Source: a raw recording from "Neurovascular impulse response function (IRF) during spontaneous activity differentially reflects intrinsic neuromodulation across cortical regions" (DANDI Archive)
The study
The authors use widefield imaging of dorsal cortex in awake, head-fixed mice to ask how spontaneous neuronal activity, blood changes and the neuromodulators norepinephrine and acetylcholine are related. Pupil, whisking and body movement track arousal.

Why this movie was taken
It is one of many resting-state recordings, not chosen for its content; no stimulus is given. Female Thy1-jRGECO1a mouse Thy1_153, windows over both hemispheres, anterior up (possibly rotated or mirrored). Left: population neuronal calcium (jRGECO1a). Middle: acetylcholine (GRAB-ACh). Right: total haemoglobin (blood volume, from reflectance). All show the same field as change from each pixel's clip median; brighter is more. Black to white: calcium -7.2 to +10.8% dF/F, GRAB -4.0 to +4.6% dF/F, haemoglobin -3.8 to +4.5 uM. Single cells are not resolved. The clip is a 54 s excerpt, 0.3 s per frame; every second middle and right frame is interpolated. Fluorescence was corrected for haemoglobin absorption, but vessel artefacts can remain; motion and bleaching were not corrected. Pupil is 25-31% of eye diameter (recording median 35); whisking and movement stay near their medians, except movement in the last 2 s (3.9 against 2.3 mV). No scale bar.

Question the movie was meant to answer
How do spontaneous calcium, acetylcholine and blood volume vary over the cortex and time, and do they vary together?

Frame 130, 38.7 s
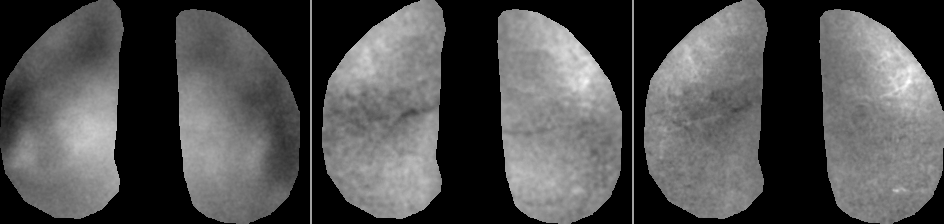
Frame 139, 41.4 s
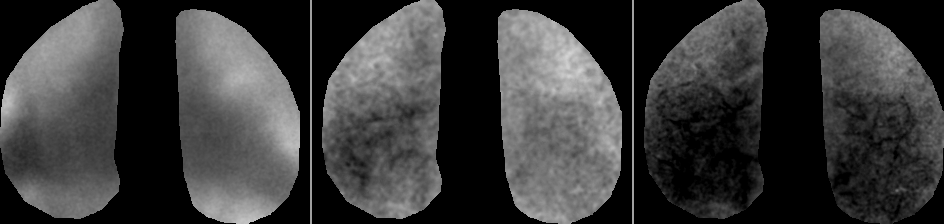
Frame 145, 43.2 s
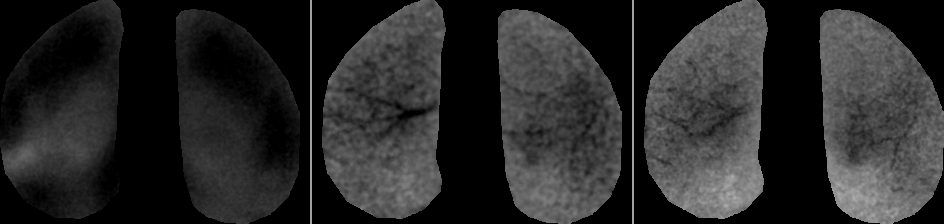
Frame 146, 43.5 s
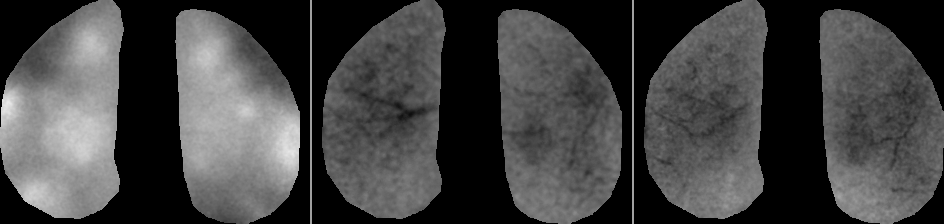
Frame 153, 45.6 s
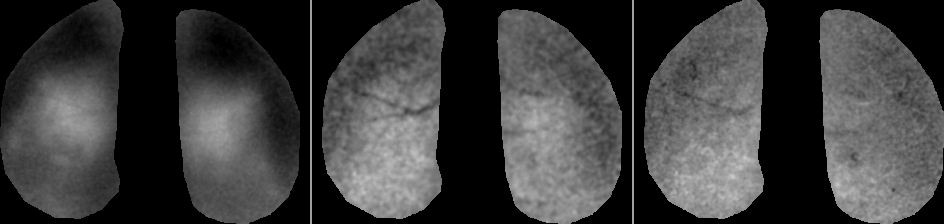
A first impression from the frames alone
Acetylcholine surge with calcium lull, followed by deep vessel emptying from which GRAB-ACh separates. GRAB-ACh rises broadly at 39.0 s and stays high to 40.2 s while calcium is low almost everywhere at 39.6 s. Blood then falls to one of its deepest troughs at 41.4 s, in middle and posterior cortex and deeper in one hemisphere. In most of the clip GRAB-ACh copies blood, yet here it stays high when vessels are nearly flat (39.9 s) and falls much less than they do at 41.4 s. The slight whisking, movement and later pupil increase suggest a micro-arousal. Acetylcholine would usually be expected to dilate, so the emptying hints at a co-released constrictor such as norepinephrine, or at lost neuronal drive.

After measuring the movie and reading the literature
One acetylcholine sensor flash before a blood drop
Once in a 54-second clip of one resting mouse, the acetylcholine sensor brightened across the cortex and the clip's fastest loss of cortical blood began about half a second later, but such flashes in the other clips were not followed by steep blood drops more often than chance.

Against the claim first: blood-corrected acetylcholine surges were followed by steep blood falls in 11 of 23 cases across five ACh movies from four mice, when 9.8 were expected. The tests that would settle cause (mutant sensor, adrenergic block, norepinephrine in the same event, full-length averages, HbO and HbR separately) could not be run here.

What is seen is one event in one movie. At 39.0 s the sensor brightens over the whole cortex by 3.5% dF/F in one 0.6 s sample, the clip's largest step, while blood changes by 0.9 uM. Blood then falls 3.43 uM in 1.8 s, the clip's fastest fall, to its second deepest trough episode at 41.4 s. The calcium lull is real but ordinary (9th percentile), and the hemisphere difference is mostly a standing gain.

The flash is unlikely to be only blood: it is stronger in tissue than over vessels and its broad pattern differs from blood (r = 0.23). Yet the sensor copies blood over the clip (r = 0.85), fine vessel texture remains, and a crude motion index peaks then. The separation at 41.4 s is the clip's largest residual, but slow sensor decay would give it.

Why blood falls is untested. Calcium kernels predict almost none of it, but they also miss most fast falls elsewhere, so this is no signature of constriction. Surplus sensor level predicts lower blood 1.8 s later in 3 of 5 ACh movies (2 of 4 mice), marginally in one and not in one; in this movie significance at 1.8 s depends on this event. Behavioural change is slight, and pupil is negatively related to the sensor over the clip. In the NE movie blood rises after raw NE rises. Ongoing vascular fluctuation is thus slightly ahead of arousal-linked constriction.

Could processing make it? Interpolation cannot: the step and trough lie on real samples. Timing is no finer than 0.6 s. Whole-cortex averaging does not create it, as three regions show it; per-pixel median subtraction does not alter changes in time. The authors' blood correction could contribute. The excerpt is 54 s of an 18-minute recording, and this moment was picked because it looked striking, so being the clip's extreme is weak evidence.

The record's abstract already reports that calcium fails to predict blood at high arousal and links norepinephrine to constriction; the paper was not found. Constriction on waking is known (PMC7758068). What is left as new is a single coincidence, at low pupil size.

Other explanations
1. Arousal-linked active constriction (norepinephrine or another agent) following the ACh surge, about 30%. For: the largest surge and the fastest fall of the clip coincide; observed fall from 39.6 to 41.4 s is -4.5/-3.3/-2.2 uM (posterior/middle/anterior) against -0.8/about 0/+0.3 from a calcium kernel; partial correlations in 3 of 5 ACh movies. Against: event counts at chance; the kernel also fails for most fast falls in the other movies; adding GRAB still leaves -1.44 uM unexplained at 41.4 s; in the NE movie blood is low at the SAME time as NE (r = -0.56) and rises 0.7-2.5 uM in the 1.8 s after its three raw NE rises. Untested in this mouse.
2. Lost neuronal drive, about 20%. For: the lull precedes the trough by about 2 s, near the 1.2-2.4 s calcium-to-blood lag, and the fall is deepest where calcium was lowest. Against: linear, longer-lag and quadratic calcium kernels predict -0.03, -0.18 and +0.28 of -3.43 uM; deeper lulls gave slower falls. Weak evidence, because the kernel explains only a third of blood variance.
3. GRAB surge mostly a blood/oxygenation-correction or motion artefact, about 15%. For: GRAB copies blood through the clip (r = 0.85); large vessels show in GRAB at 39.9-40.5 s; vessel-edge index highest at 39.0 s. Against: a 3.5% step with only 0.9 uM blood change; tissue exceeds vessels; broad pattern unlike blood.
The separation at 40.8-41.4 s needs no special cause: slow sensor decay would give it, and GRAB falls to -1.92% by 42.6 s.

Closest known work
Nearest opened: PMC7758068 (opened at passages): arterioles constrict rapidly on waking and [HbT] behaves similarly at the REM-to-awake transition. Same direction with arousal; differs in being full sleep-wake transitions with no ACh sensor. Left as new: only the single coincidence of an ACh-sensor surge with a fast fall in a small-pupil period.
PMC11177117 (opened): same sensors and blood imaging; spontaneous ACh highly correlated with calcium; no surge in a calcium lull in the passages read.
PMC5105162 (opened): NE then ACh axon activity around pupil dilations in still mice; no blood; its NE-first order makes a constrictor acting after ACh less simple.
PMC11209646 (opened): blood negatively related to pupil in frontal/motor cortex; here the fall is strongest posteriorly.
PMC12692548 (opened): review of NE-driven slow vasomotion; primary paper not opened.
PMC13251989 (opened): ACh follows pupil and face movement; no blood in passages read.
PMC10592480 (opened): resting calcium patterns vary with arousal; no ACh in passages read.
PMC10661869 (ACh/calcium mesoscale): not available.

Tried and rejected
Measurements against the constriction reading:
- Surge-to-fall counts at chance: 11 of 23 in ACh movies, 9.8 expected.
- Calcium kernels under-predict most fast falls with or without a surge, so failure here is not specific.
- Removing the event makes the 1.8 s partial correlation in main non-significant; time reversal, expected to lose or flip the effect, stays negative in rec_16137743 (-0.29).
- rec_16137789 shows no relation (+0.14). Some a check lags and variants were not significant, and several lags were tried without correction.
- GRAB rises (rather than levels) give no partial correlation in main (-0.05). Four raw rises in main: blood -1.91, +0.57, +1.12, -2.71 uM.
- Surge map against blood-fall map: r = -0.67, inside the -0.79 to +0.81 range for any interval.
- Ca+GRAB leaves 41.4 s as the most negative residual.
- NE movie: blood rises after raw NE rises.
- Over the clip pupil is negatively related to GRAB (-0.51), the opposite of an arousal marker, with 27 bins.
- The hemisphere difference is mostly a standing gain.

